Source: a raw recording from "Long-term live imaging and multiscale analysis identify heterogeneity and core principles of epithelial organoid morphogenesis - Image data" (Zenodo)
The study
The authors seeded patient-derived human cholangiocarcinoma organoids and adult mouse pancreas organoids as cell clusters in matrix gel in FEP-foil cuvettes and filmed many in parallel for up to seven days, to describe behaviour of cells, individual organoids and whole cultures. No treatments were compared.

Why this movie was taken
It is one of many excerpts collected to document untreated organoids; the authors chose its region and time window from a longer recording. It shows mouse pancreas organoids (Rosa26-nTnG). Grey is nuclear tdTomato; cell outlines and lumen are unlabelled. Single panel, Zeiss Lightsheet Z.1, 20x/1.0, about 1.02 µm per pixel. 15 frames, 30 min apart, 0 to 7 h from the first frame; time after seeding is unknown. Medium was exchanged about every 48 h, at unknown times. It is a maximum-intensity z-projection, so near and far walls and neighbouring objects overlap. Contrast is fixed, without drift correction; the brightest nuclei saturate. The first and last frames were rescaled to match their neighbours, so small brightness differences there are unreliable.

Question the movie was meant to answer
What, if anything, changes in the size, shape, position and nuclei of the organoids over these 7 h?

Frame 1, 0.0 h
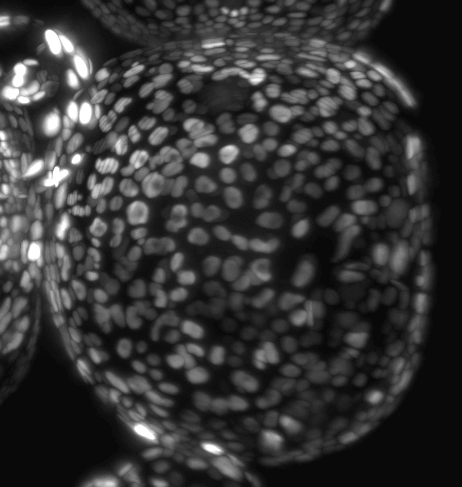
These mouse pancreas organoids are probably duct-like epithelial cysts, each a single cell layer around a fluid-filled lumen. In such cultures, cells joined by tight junctions pump ions inward and water follows, so pressure stretches the wall while division adds cells to it; a leak or rupture lets the cyst shrink. Every cell should carry tdTomato in its nucleus, so the reporter shows where nuclei are and how they are shaped, while lumen and cell borders must be inferred. With no treatment applied, the seven hours test whether secretion, growth and cell turnover visibly change the cysts.

The central organoid is already large and distended, with hundreds of nuclei. At its rim the nuclei are thin and lie along the surface, as expected of a stretched wall seen edge-on; across its face they are rounder and separated by dark spaces, which need not be gaps because cytoplasm is unlabelled. Its outline flattens where it meets neighbours above and to the left, suggesting mutual pressing, though projection could exaggerate contact. A smaller neighbour has much brighter nuclei, some clustered within its outline, possibly compacted or shed cells. The stripes in many nuclei probably come from the projection, not chromatin. I see no unambiguous mitosis, and one frame cannot distinguish swelling from steady state.

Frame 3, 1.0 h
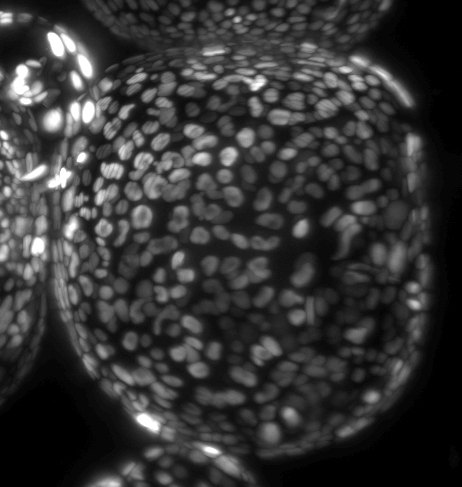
The central cyst holds steady for the first half hour, then shrinks slightly by 1.0 h. Its top, bottom and left walls move inward together while the right wall barely moves, so this is not drift alone; the diameter falls by roughly 3%. Such a rapid, coordinated change suggests that some lumen fluid escaped, perhaps through a small leak, or that the wall contracted. The left neighbour's wall advances and stays apposed, and the upper neighbour's nuclei shift the same way, consistent with both filling the released space, though their own swelling could also be pushing.

Near the top of the central cyst, a nucleus-poor patch with a broad, dim haze is present until 0.5 h; at 1.0 h new, dim nuclei stand inside it while the nuclei around it keep their places. This is probably a cell finishing division: tdTomato spread through the cell once the nuclear envelope broke down, then gathered again into daughter nuclei. A far-wall nucleus coming into view is an alternative. On the right rim, two compact nuclei that were already separate at the start brighten and now stand out; with no haze before them, condensation or turning in depth fits better than division. Most other nuclei keep their neighbours, so the wall remains intact as a sheet.

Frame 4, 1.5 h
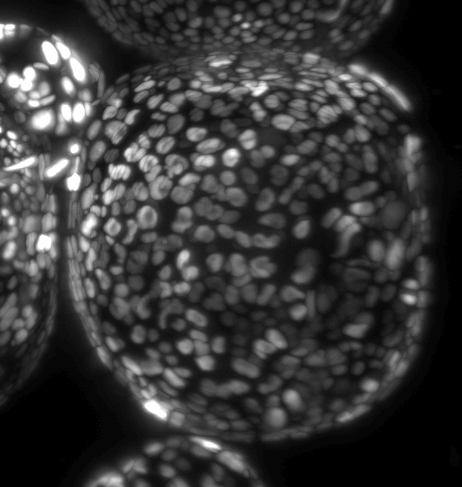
The central cyst goes on shrinking, and faster: its diameter falls another 4–5%, which for a roughly spherical cyst means losing over a tenth of its enclosed volume in half an hour. Its bottom and left walls retract most while the right wall stays put, and nuclei shift less the closer they lie to that side. This graded convergence rules out simple drift; the right side may be held by matrix. Nuclei keep their neighbours and draw closer, so cell loss cannot explain the change. Lumen fluid is probably leaking out, perhaps with wall contraction, but no breach is visible.

The left, lower and upper neighbours' walls advance into the released space, by swelling or by being drawn along. The bright-nuclei cyst behaves differently: its top drops and its right-side nuclei pull away from the central cyst, so it may be deflating or shifting too. A cross-shaped bright object at the junction resolves into two separate nuclei, showing it was an overlap. The right-rim pair draws slightly closer together. In the upper part of the central cyst, one round nucleus that was sharp at 1.0 h gives way to a broad, dim haze, possibly reporter release at mitotic entry.

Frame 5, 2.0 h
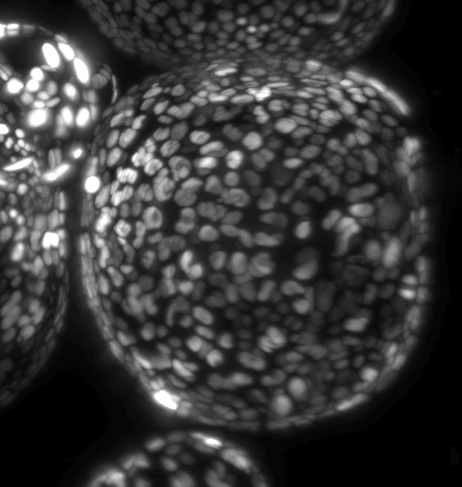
The central cyst keeps shrinking, losing roughly another 4% of its diameter and again about a tenth of its enclosed volume if it is near-spherical. Left, upper and lower walls converge on the nearly stationary right side, and nuclei crowd together while keeping their neighbours. A wall that stays smooth and rounded during such a steady loss suggests gradual fluid escape with elastic or contractile recoil, rather than abrupt collapse.

The left neighbour's facing wall follows by almost the same distance, while its deeper nuclei move less. It is therefore extending toward the central cyst, drawn through intervening matrix or swelling into released space. The bright-nuclei cyst now bulges the same way, with thin nuclei outlining its right edge, weakening my earlier suggestion that it was deflating.

At the junction, an irregular bright object becomes a compact sphere that moves with the central wall. It may be a rounding or dying cell, or an overlap now resolved; no division is demonstrated.

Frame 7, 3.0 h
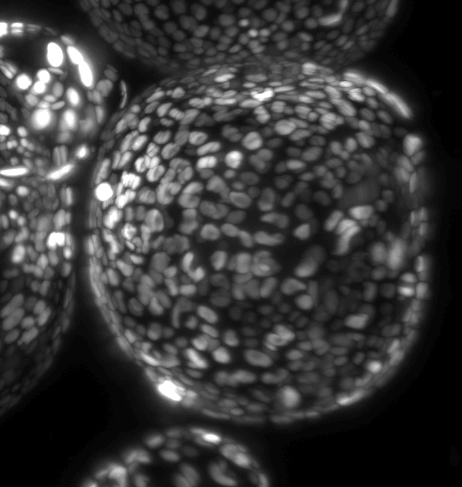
The central cyst deflates in steps rather than continuously: by 2.5 h its wall stops and even gives back a little under 1% in diameter, then draws inward again, taking about 3% off (roughly 8–9% of the volume if near-spherical). The pause means fluid loss and secretion briefly balanced, or a leak resealed and reopened. Left, top and bottom walls again converge on the anchored right side, and the neighbours' facing walls follow.

Individual nuclei also change. In the bright-nuclei cyst, one of two adjacent nuclei loses its sharp edge by 2.5 h, leaving a larger, dimmer haze that remains at 3.0 h. In the central cyst's right half, two touching nuclei (or one two-lobed nucleus) likewise dissolve by 2.5 h into one broad haze, still present at 3.0 h, while a bright nucleus beside it stays sharp. Nuclear tdTomato spreading into the cytoplasm would fit envelope breakdown at mitotic entry in both; no daughters are seen yet. Not every haze need be mitosis: a round one near the right wall had been there since the start and disappears only at 3.0 h, long for an ordinary division.

The compact bright sphere travels with the wall, so it is probably attached. Nuclei just inside it have brightened steadily since 1.0 h and now begin to saturate, more than crowding explains.

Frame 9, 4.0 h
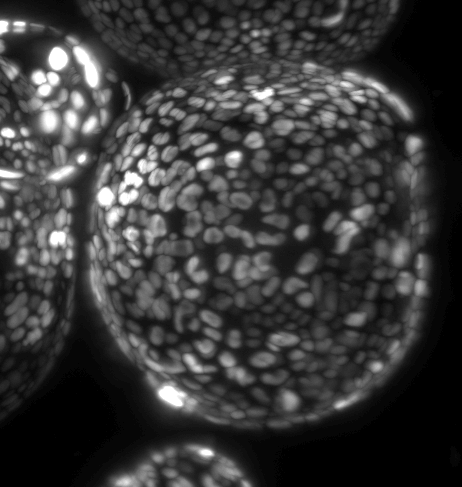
The central cyst's deflation bottoms out and reverses: its left, top and lower walls draw in slightly until 3.5 h, then move outward by 4.0 h, regaining roughly 2% in diameter while the right side stays anchored. The epithelium must still hold pressure, so a leak has probably resealed and secretion now exceeds loss; relaxation of a contracted wall is an alternative.

The lower neighbour does the opposite. It is steady until 3.5 h, then its visible cap retracts, narrows and its nuclei crowd together, suggesting rapid fluid loss, though partial displacement is possible. The central cyst's bottom wall advances into the freed space, so each cyst may limit its neighbour.

A division probably completes in the central cyst's right half: the haze separates into two dim lobes at 3.5 h and two sharp, round nuclei stand there at 4.0 h. This sequence fits tdTomato release at envelope breakdown and re-import into two new nuclei, and is hard to get by refocusing because adjacent nuclei stay sharp. In the bright-nuclei cyst one oval nucleus replaces the haze by 3.5 h, without a clear daughter pair, and one round bright body moves farther than nearby wall nuclei to join two others, supporting shed cells loose in the lumen. At the right rim the bright pair fuses into a single rounded body with two caps, so these were not two separating daughters; a dying or swollen cell is possible.

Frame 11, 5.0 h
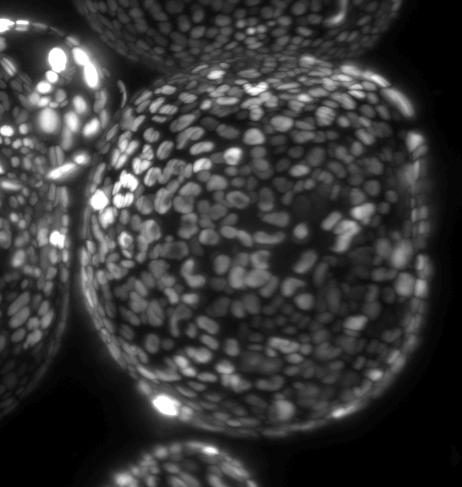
The central cyst keeps reinflating through both half hours, gaining about 3% in diameter, or roughly a tenth in volume if near-spherical. Its left, top and lower walls move outward while the right side stays nearly fixed, and nuclei spread apart with their neighbours retained. This favours a resealed wall refilled by secretion, though relaxation could contribute. The left neighbour's facing wall retreats, probably pushed back. The lower neighbour's cap broadens slightly, so its retraction has stopped.

In the lower part of the central cyst, a sharp oval nucleus becomes a larger, dim haze by 4.5 h while adjacent nuclei stay sharp, making refocusing unlikely. By 5.0 h the haze contains two faint lobes. The order repeats that of the earlier division in the right half and again fits mitosis: tdTomato probably spreads at envelope breakdown and begins returning to two daughter nuclei, though separate daughters are not yet clear. Here the start is cleaner, because a single nucleus was visible beforehand.

In the bright-nuclei cyst, the small round bodies rearrange while wall nuclei barely move, again suggesting loose luminal cells. The nuclei beside the bright sphere stay saturated although the wall is spreading again, so their brightening was not just crowding.

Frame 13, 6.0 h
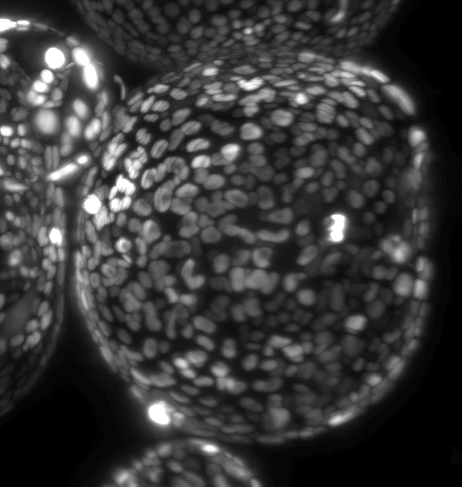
The central cyst keeps reinflating, now more slowly: it gains about 2% in diameter (5–7% in volume if near-spherical), with its left and lower walls still advancing and the right side fixed. Secretion thus probably still exceeds loss through a resealed wall. The left neighbour's facing wall retreats by a similar amount, and the lower cap broadens slightly until the two cysts almost touch.

By 5.5 h two adjacent oval nuclei occupy the site of the two-lobed haze and both persist at 6.0 h, strengthening the case for a completed division. In the left neighbour, two long, parallel nuclei still sharp at 5.5 h give way together by 6.0 h to one large, dim haze beside sharp nuclei, fitting reporter release at envelope breakdown in a cell with two nuclei or in two neighbours at once.

In the central cyst's right half, a loose group of nuclei brightens by 5.5 h, then draws together by 6.0 h into one compact, saturated body covering a smaller area with little change in total signal. Dying cells drawing together, possibly shed, would explain this; reorientation in depth is an alternative. Nearby, against the right wall, two blurred nuclei that had lain side by side since the start break up into several bright lobes, as fragmenting nuclei of a dying cell might.

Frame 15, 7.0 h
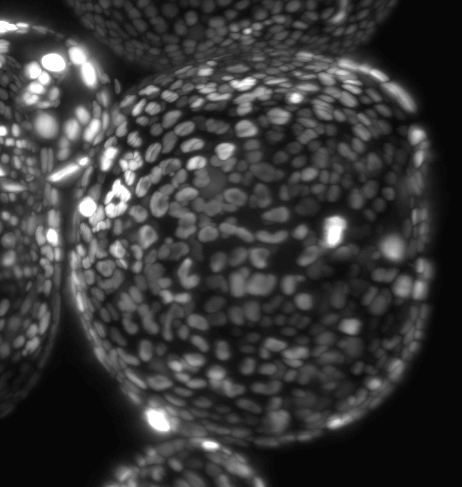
The central cyst is still refilling at 7.0 h, but gently: its diameter grows another 1–2% (about 4–5% in volume if near-spherical) as the left and lower walls advance from the fixed right side. The left neighbour's facing wall retreats again, and the lower neighbour's cap now meets or overlaps the central wall in projection. Secretion probably still exceeds leakage, although by these estimates the starting size is not regained.

In the central cyst's upper left, a nucleus still defined at 6.5 h gives way by 7.0 h to a broad, edgeless haze, probably reporter release at mitotic entry. The left neighbour's haze persists at 6.5 h and is gone by 7.0 h, when two or three dim, smaller nuclei stand on its site. This fits mitotic exit with tdTomato just returning to new nuclei, though which are sisters cannot be told.

The lobed body near the right wall becomes one bright, smooth, rounded mass by 6.5 h and stays so, which fits fragments of a dying cell rounding up or a swollen dying cell, and argues against new daughter nuclei forming there. The saturated body stays compact, and loose bodies keep rearranging in the bright-nuclei cyst.

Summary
These cysts are epithelial shells whose size probably reflects a balance of ion-driven fluid secretion, wall tension and leakage, with division and death changing the wall slowly; in other pancreatic organoids lumen pressure depends on how well the epithelium is sealed (PMC12807866). The central cyst was steady until 0.5 h, then shrank in steps, with a pause at 2.5 h, to a minimum at 3.5 h. By 3.0 h its diameter was about 13% below the start, a loss of roughly a third of its volume if near-spherical, and about 15% below at 3.5 h. From 4.0 h it swelled again, ending about 5–7% below its starting diameter, so around half the lost volume returned.

Nuclei crowded and then spread while mostly keeping their neighbours, so lumen fluid rather than cell number probably drove both phases. A leak that resealed fits best, with wall contraction and relaxation as an alternative; an osmotic effect of a medium change cannot be excluded. Another untreated cyst of this dataset also lost about a tenth of its diameter within 1.5 h and later regained part of it, so such episodes are not unique to this cyst. Meanwhile some nuclei dissolved into haze and re-formed, probably in mitosis, and a few probably died.

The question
The movie answers this partly. Size change is clear for the central cyst (0.0, 1.5 and 3.0 h for shrinkage; 5.0 and 7.0 h for refilling). It stays rounded, and its right wall hardly moves while the left wall travels over a tenth of the diameter, so its centre shifts without the organoid simply drifting. The neighbours are cropped, so their facing walls can be followed but not their volumes; the lower one's cap retracts abruptly at 4.0 h. Nuclei change too: haze gives way to two nuclei twice in the central cyst (2.5–4.0 h and 4.5–5.5 h), and a saturated body forms (5.5–6.0 h). The cause of deflation is not shown, because lumen and cell borders are unlabelled. I give sizes mainly as ratios; if the stated scale holds, the cyst starts about 0.4 mm wide and typical nuclei are 16–19 µm long, which is large but possible in a stretched wall.

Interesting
First, neighbouring cysts appear mechanically coupled: the left, upper and lower neighbours' walls moved toward the central cyst as it shrank, and the left one was pushed back as it refilled, while the central cyst's right wall stayed fixed. Matrix between them may transmit force, and stiffer matrix or adhesion may hold the right side. The correlated motion is certain, its cause is not. Beads in the gel and laser puncture of one cyst would test it.

Second, the reporter may double as a mitosis marker, with nuclear tdTomato released at envelope breakdown. I am fairly confident for the two haze-to-two-nuclei events, less so for the others, and a round haze that lasted from 0.0 to 2.5 h shows that haze alone is not enough. Adding a chromatin label would test this, and would show whether division rate changes as the wall stretches.

Third, a group of nuclei in the central cyst became one saturated body by 6.0 h, and stayed compact at 7.0 h; a nearby pair of nuclei broke into lobes and rounded up. Several cells may have died and been extruded, though overlap in depth could mimic this. Nuclei beside the bright sphere in the left wall also brightened from 1.0 h and stayed bright through refilling, which may be stress or compaction. Confidence is low to moderate; the original z-stacks and a caspase-3 reporter would decide.

